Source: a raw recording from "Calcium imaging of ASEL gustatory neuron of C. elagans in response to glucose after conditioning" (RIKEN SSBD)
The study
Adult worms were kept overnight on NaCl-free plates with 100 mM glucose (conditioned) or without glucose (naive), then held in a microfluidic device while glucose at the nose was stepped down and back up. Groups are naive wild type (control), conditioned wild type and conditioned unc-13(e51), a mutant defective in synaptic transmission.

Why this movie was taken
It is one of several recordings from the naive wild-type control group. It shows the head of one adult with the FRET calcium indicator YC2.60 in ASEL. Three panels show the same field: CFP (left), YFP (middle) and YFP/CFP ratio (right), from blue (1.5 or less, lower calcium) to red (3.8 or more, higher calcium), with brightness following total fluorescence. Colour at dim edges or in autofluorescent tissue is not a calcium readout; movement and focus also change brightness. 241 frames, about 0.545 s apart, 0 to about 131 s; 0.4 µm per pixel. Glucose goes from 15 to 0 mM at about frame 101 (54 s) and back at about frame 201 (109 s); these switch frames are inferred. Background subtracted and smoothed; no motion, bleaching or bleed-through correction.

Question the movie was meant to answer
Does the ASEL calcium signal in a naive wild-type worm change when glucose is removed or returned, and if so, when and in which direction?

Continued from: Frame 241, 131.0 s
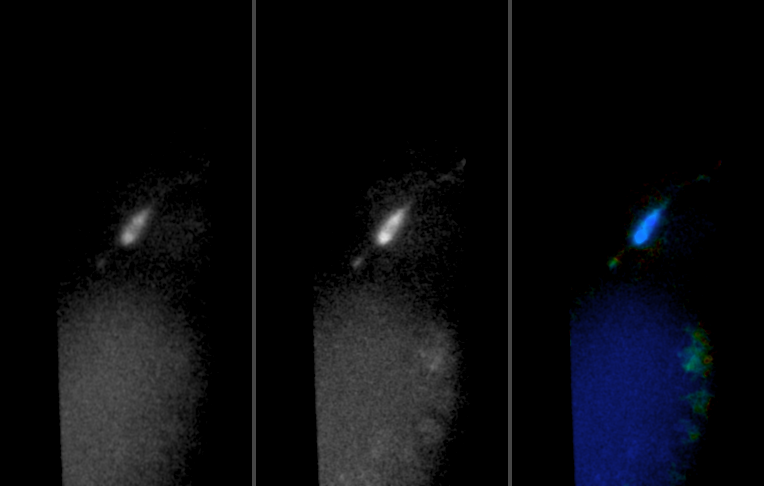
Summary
ASEL is a taste neuron. Depolarization, by its sensory ending or by synaptic input, lets calcium in, and pumps and buffers then lower it. YC2.60 reports the balance as the YFP/CFP ratio.

Before the inferred removal, ASEL was not silent. The soma's ratio rose to about 3.2 at 5.5 s and again, weakly, to 2.2 at 20.2 s, then declined to a quiet low of about 1.8–1.9 from roughly 40 s. A steep rise began between 54.6 and 55.1 s and peaked near 3.9 at about 60 s. It decayed to about 2.7 by 74 s and 2.3 by 85.2 s, not to its starting level. A second, smaller rise reached 2.9–3.0 at 89.5–91.7 s, and calcium then fluctuated at about 2.4–2.8 until the return. From 109.2 s it fell without pause to about 1.9 at 122.3 s and 1.75 from 126 s to the end.

The autofluorescent tissue kept a low ratio in its interior, but higher-ratio patches spread along one flank from about 30 s onward. It is therefore only a partial control for motion and bleaching, although these drifts are slow and do not match the soma's changes.

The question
Yes for removal, probably for return. Calcium rose within about a second of the inferred glucose removal, the largest and fastest change in the recording. It fell from within about a second of the inferred return and reached the pre-removal level in about 13 s.

In this worm alone coincidence is possible, since ASEL also fired without a step. Three other naive recordings in the dataset strengthen the removal response: in each, the steepest rise falls at the same switch. After return, the fall begins or steepens at the switch in two of them; the third was already declining. All three end below their pre-removal level. The return effect is therefore likely but less certain. Switch times are inferred, and osmotic and no-step controls are still needed.

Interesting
1. ASEL was active under steady glucose (5.5 and 20.2 s). This could be intrinsic activity, network input, or a response to light or flow. I am fairly sure of the first rise; the second is small but spans several frames. Other naive worms also show rises before the step. Recording without steps, at varied illumination, in naive wild type and unc-13 would separate these; unc-13 largely spares neuropeptide release, so unc-31 would help.

2. ASEL's response only partly faded while glucose was absent, leaving an uneven, raised level that ended at the return. The cell may signal both the change and, more weakly, the absence of glucose, with the rise by 87.3 s a rebound or spontaneous event. I am confident of the incomplete fall, unsure of its cause. Two glucose-conditioned unc-13 recordings also rise at removal and fall at return, so fast transmitter release may not be essential, though conditioning differs too. Longer removals, an osmotic control such as sorbitol, and tax-4 mutants would test this.

3. At 55.1–55.7 s both neurites read higher than the soma, although all three start to rise in the same frame. Calcium may climb faster in thin processes, either by local entry or because of their high surface-to-volume ratio. Confidence is low because their CFP is dim, which inflates the ratio. Faster imaging with channel registration and a brighter indicator would test it.

